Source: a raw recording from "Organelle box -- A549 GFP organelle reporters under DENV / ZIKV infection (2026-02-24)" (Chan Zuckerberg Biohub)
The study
Live A549 human lung adenocarcinoma cells, each well carrying one GFP-tagged organelle marker, were imaged in 3D every 6 h on a spinning-disk confocal. There were two uninfected wells, one Dengue-virus well and one Zika-virus well per marker.

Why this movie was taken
It is one of 17 uninfected control fields with this marker (wells A4 and B4), for comparison with 9 Dengue and 9 Zika fields. This one is from well A4; no virus was added. Left panel: GFP-tagged ATG101, a marker for autophagosome formation sites, as a maximum projection that may not span the cells' whole depth. Right panel: label-free phase of the same field, a single plane. Both are grey; 0.352 µm per pixel. There are only 4 frames, at 0, 6, 12 and 18 h after the first frame; filming began a few hours after virus was added to the infected wells. Cells can move, divide or detach unseen between frames. GFP is shown with gamma 0.7 and fixed contrast, and the brightest parts can saturate. Bleaching, drift and focus are uncorrected. Fields of one well may overlap. Nobody chose this field for its content, so it may be uneventful.

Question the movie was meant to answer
In uninfected cells, what do the ATG101 signal and the cells' number, shape and arrangement look like over 18 h, and does anything change?

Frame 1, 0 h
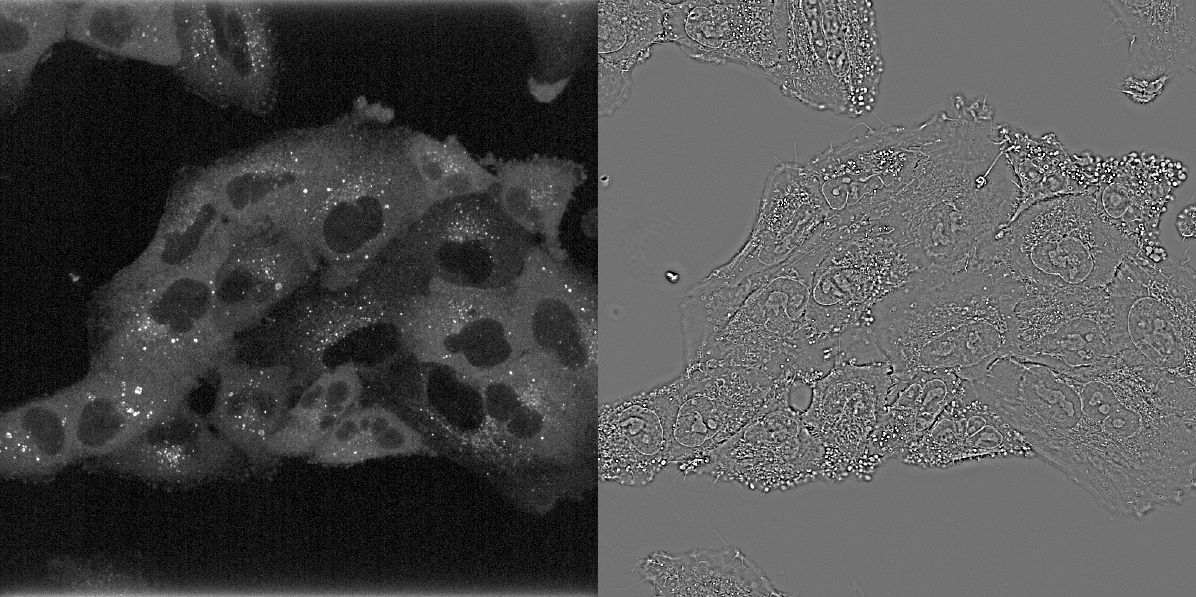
These are A549 lung adenocarcinoma cells, an epithelial line, carrying GFP-tagged ATG101. From other work, ATG101 pairs with ATG13 in the ULK1 complex, together with ULK1 and FIP200. In fed cells, mTORC1 restrains this complex and most of it is dispersed in the cytosol. When autophagy starts, it gathers briefly, for minutes, at sites on the ER where phagophores form. Frames 6 h apart can therefore sample how many puncta exist, but cannot follow any one of them. With no virus added, the field shows the baseline against which Dengue or Zika effects on autophagy can be judged.

At 0 h the cells form a cohesive, spread island of roughly fifteen to twenty, with open substrate around it. Most ATG101 is diffuse in the cytoplasm and largely excluded from the nuclei, as expected of a mostly unassembled pool. Nearly every cell also has puncta, often clustered beside the nucleus, which suggests basal autophagy initiation. A few larger, ring-like bodies are probably ATG101 around cargo or on vesicles, though aggregates or lysosomal autofluorescence could look similar. Cytosolic level and puncta number vary between neighbours. Two small cells at the lower margin contain several rounded ATG101-free compartments, either vacuoles or lobed nuclei. Beaded, refractile margins on some edge cells suggest blebbing or retraction, but most cells look flat and healthy.

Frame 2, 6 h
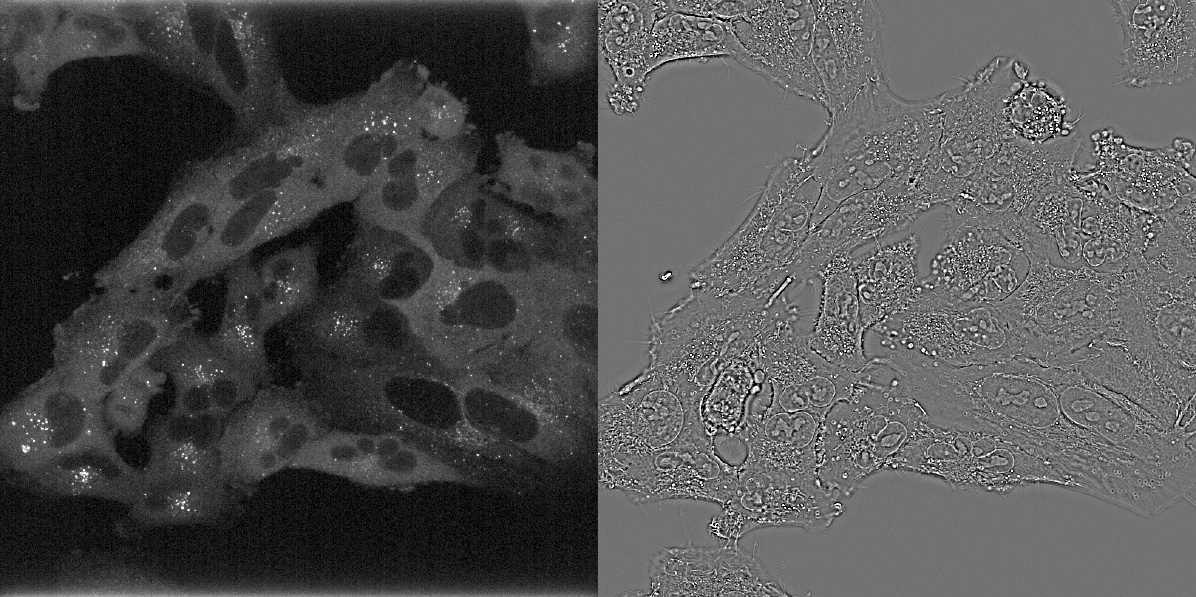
The epithelial island has loosened and rearranged. Cells along its upper-left flank have elongated into a band, and cell-free gaps have opened inside the sheet behind it. The island has also joined the group above: a weakly expressing, apparently binucleate cell of that group has spread a broad lamella across the roughly 12 µm of bare substrate that separated them, while the island's own margin there barely moved. Migration, spreading and local contact remodelling probably explain this. More, smaller cells crowd the lower left, consistent with unseen divisions, though cells could also have moved in.

Two cells have rounded up, one at the upper tip, which keeps a cluster of puncta, and one at lower left. The lower one is oval with irregular, blebbing edges. Its ATG101 is diffuse with no clear nuclear void, a short, faint darker bar and few puncta. It may be mitotic, with chromosomes excluding the protein, but phase shows no chromosome plate, so retraction or injury fits nearly as well.

Elsewhere the cytosolic pool looks similar, and puncta still cluster beside nuclei, most compactly in the small cells: basal autophagy without a field-wide surge. The lower-margin cells still hold several ATG101-free compartments, and phase outlines with nucleolus-like bodies now favour lobed or multiple nuclei over vacuoles.

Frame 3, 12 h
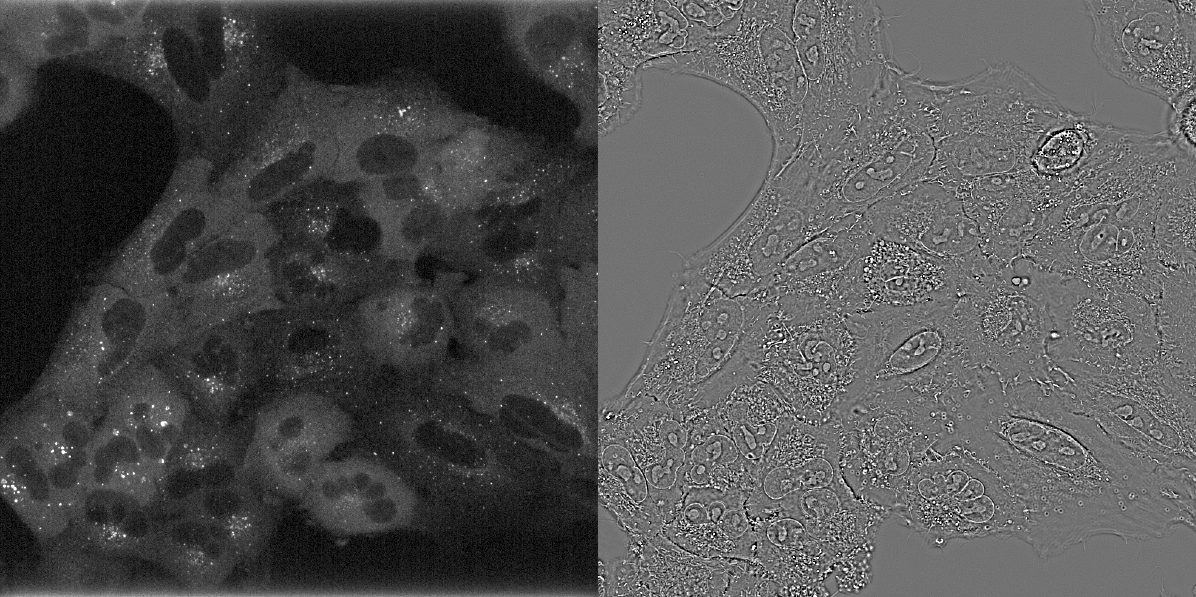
The epithelial sheet has closed up again. Cells have spread into the gaps that opened by 6 h, leaving only small openings, and they now cover about 84% of the field, against roughly 73% before. The upper flank has a smooth, broad border in place of beaded, retracting margins, its junction with the group above has widened, and the cell at the upper right has spread down to touch the sheet at a narrow contact. Part of the lower-left edge is still beaded. Spreading, migration and renewed contacts probably did this, with unseen divisions adding cells to the crowded lower left. The loosening was thus transient for the sheet, though different cells may have filled the gaps.

The rounded lower-left cell is gone. Spread cells occupy its place, which fits either completed mitosis or simple respreading; its fate cannot be traced. A compact, refractile cell persists near the upper edge, possibly the one that had rounded there.

Both lower-margin cells remain attached, now broader, with several nuclear outlines containing nucleoli. This strengthens the multilobed or multinucleate reading; earlier failed division is a guess.

ATG101 puncta still cluster beside many nuclei. Lower-left cells still hold coarse, bright bodies, as cells there have since 0 h; these are somewhat more numerous now but no larger, and may be larger ATG101 assemblies or lysosomal autofluorescence. The multinucleate pair has mostly diffuse ATG101. Autophagy initiation thus looks heterogeneous, without a field-wide rise.

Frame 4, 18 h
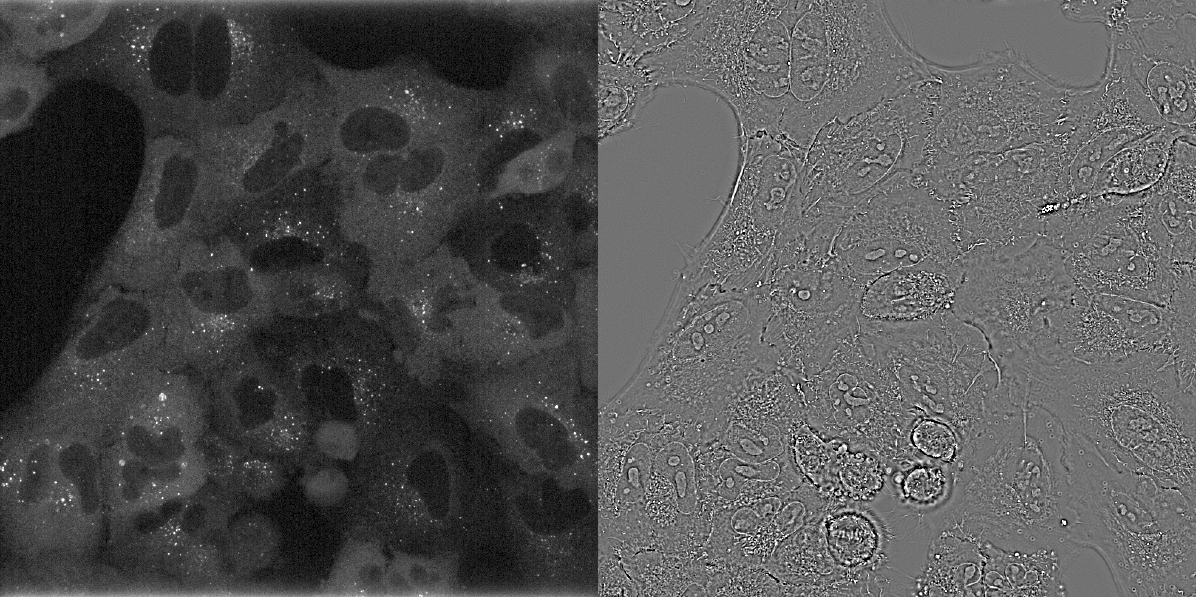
The sheet keeps filling its surroundings, now about 90% of the field, while several cells near its lower margin round up, at least one of them to divide. One rounded cell, about 19 µm across, has a central striped bar in phase that resembles a metaphase plate. Its ATG101 is diffuse, with no nuclear void and only a few faint puncta. From other work, CDK1 represses autophagy initiation in mitosis (PMC7138195), which would fit. Just above it, two small, round neighbours, each about 14 µm across, contain diffuse ATG101 with no clear nuclear void and no obvious puncta. They could be daughters late in mitosis, but no chromatin-shaped void shows in either; rounding to detach or die remains possible. A refractile, lobed cell or pair beside them retains puncta, so its state is less clear.

The multinucleate pair has left its 12 h position but has probably only migrated. At the bottom edge, partly outside the field, lie two touching cells with bright, mostly diffuse ATG101 and clustered, nucleolus-bearing compartments, in the same side-by-side order. That would mean a move of very roughly 35–50 µm in 6 h. At the upper right, the narrow contact has broadened across open substrate, and the compact cell is gone from its earlier site; a spindle-shaped cell nearby may be it.

Spread cells still hold perinuclear ATG101 puncta, while the lower-left group has fewer of the largest bodies. Across 18 h the field's total of puncta stays nearly constant as cells spread and multiply, so autophagy initiation looks basal and variable between cells, without a sustained rise.

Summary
ATG101 works with ATG13, ULK1 and FIP200 to start autophagy; from other work, this complex is mostly dispersed in fed cells and gathers briefly at phagophore sites on the ER, where its partner ATG13 stays for only about 3 min (PMC7138195). The A549 cells fit that resting state throughout: most ATG101 is diffuse in the cytoplasm and largely excluded from nuclei, with puncta in many cells, often beside the nucleus.

The epithelium itself changed more. At 0 h it was a cohesive island, beaded and possibly retracting at some edges. By 6 h gaps had opened inside the sheet, two cells had rounded, and an apparently binucleate cell of the group above had spread across to join the island. By 12 h spreading cells had closed most gaps, and crowding had increased at lower left. By 18 h the sheet covered about 90% of the field, and several cells near its lower margin had rounded, one with a metaphase-like plate. Migration, spreading and probable division explain this best, although no division was followed to completion.

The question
The movie answers it partly. All four frames show diffuse cytoplasmic ATG101 plus puncta that vary between neighbours. The total of detectable puncta stays near 1,000 per frame while cell-covered area grows by about 40%, so there is no sustained rise and, if anything, fewer puncta per area. Two fields from the other uninfected well show no such net fall at looser detection, so thinning, focus or bleaching could contribute here. Coarse bodies occupy lower-left cells from 0 h, are most numerous at 12 h and are fewer at 18 h.

The cells do change: the sheet loosens at 6 h, closes at 12 h and fills more of the field at 18 h (roughly 60–65, 73, 84 and 90% covered), with visibly more cells than at 0 h. Other uninfected fields also filled in. Division and immigration cannot be separated. Six-hour gaps miss short-lived puncta, and puncta number alone does not measure autophagic flux. One field cannot define the uninfected range.

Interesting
1. The metaphase-like cell at 18 h has diffuse ATG101 and only a few faint puncta, and two small round cells beside it have none. In a field of the other uninfected well, two cells with an ATG101-dark metaphase plate also lack obvious puncta. Autophagy initiation may be reduced in mitosis, as omegasome-marker imaging reports (PMC7138195), although another study finds that ULK1–ATG13 promotes mitotic autophagy (PMC7282624). Confidence is low to moderate: rounded cells are thick, the projection may miss puncta, and the small round cells may be dying. Test with a chromatin marker, full-depth stacks and imaging every few minutes.

2. Two lower-margin cells contain several ATG101-free compartments at 0, 6 and 12 h, with nucleolus-bearing outlines in phase, and probably reappear at the bottom edge at 18 h, having migrated together. They are probably multilobed or multinucleate, perhaps after failed division. Cells with lobed nuclei also occur in another uninfected well. I am fairly confident of the nuclear identity, less so of the 18 h match, and not of the cause. Test with DNA and lamin staining and lineage tracking.

3. Neighbours sharing the same medium differ in puncta, and a few lower-left cells hold coarse bodies, the largest already present at 0 and 6 h. These could be ATG101 on cargo, aggregates or autofluorescent lysosomes. The variation is clear; its meaning is uncertain. Test with untagged controls, FIP200, LC3 and LAMP1 co-staining, and ULK1 inhibition.

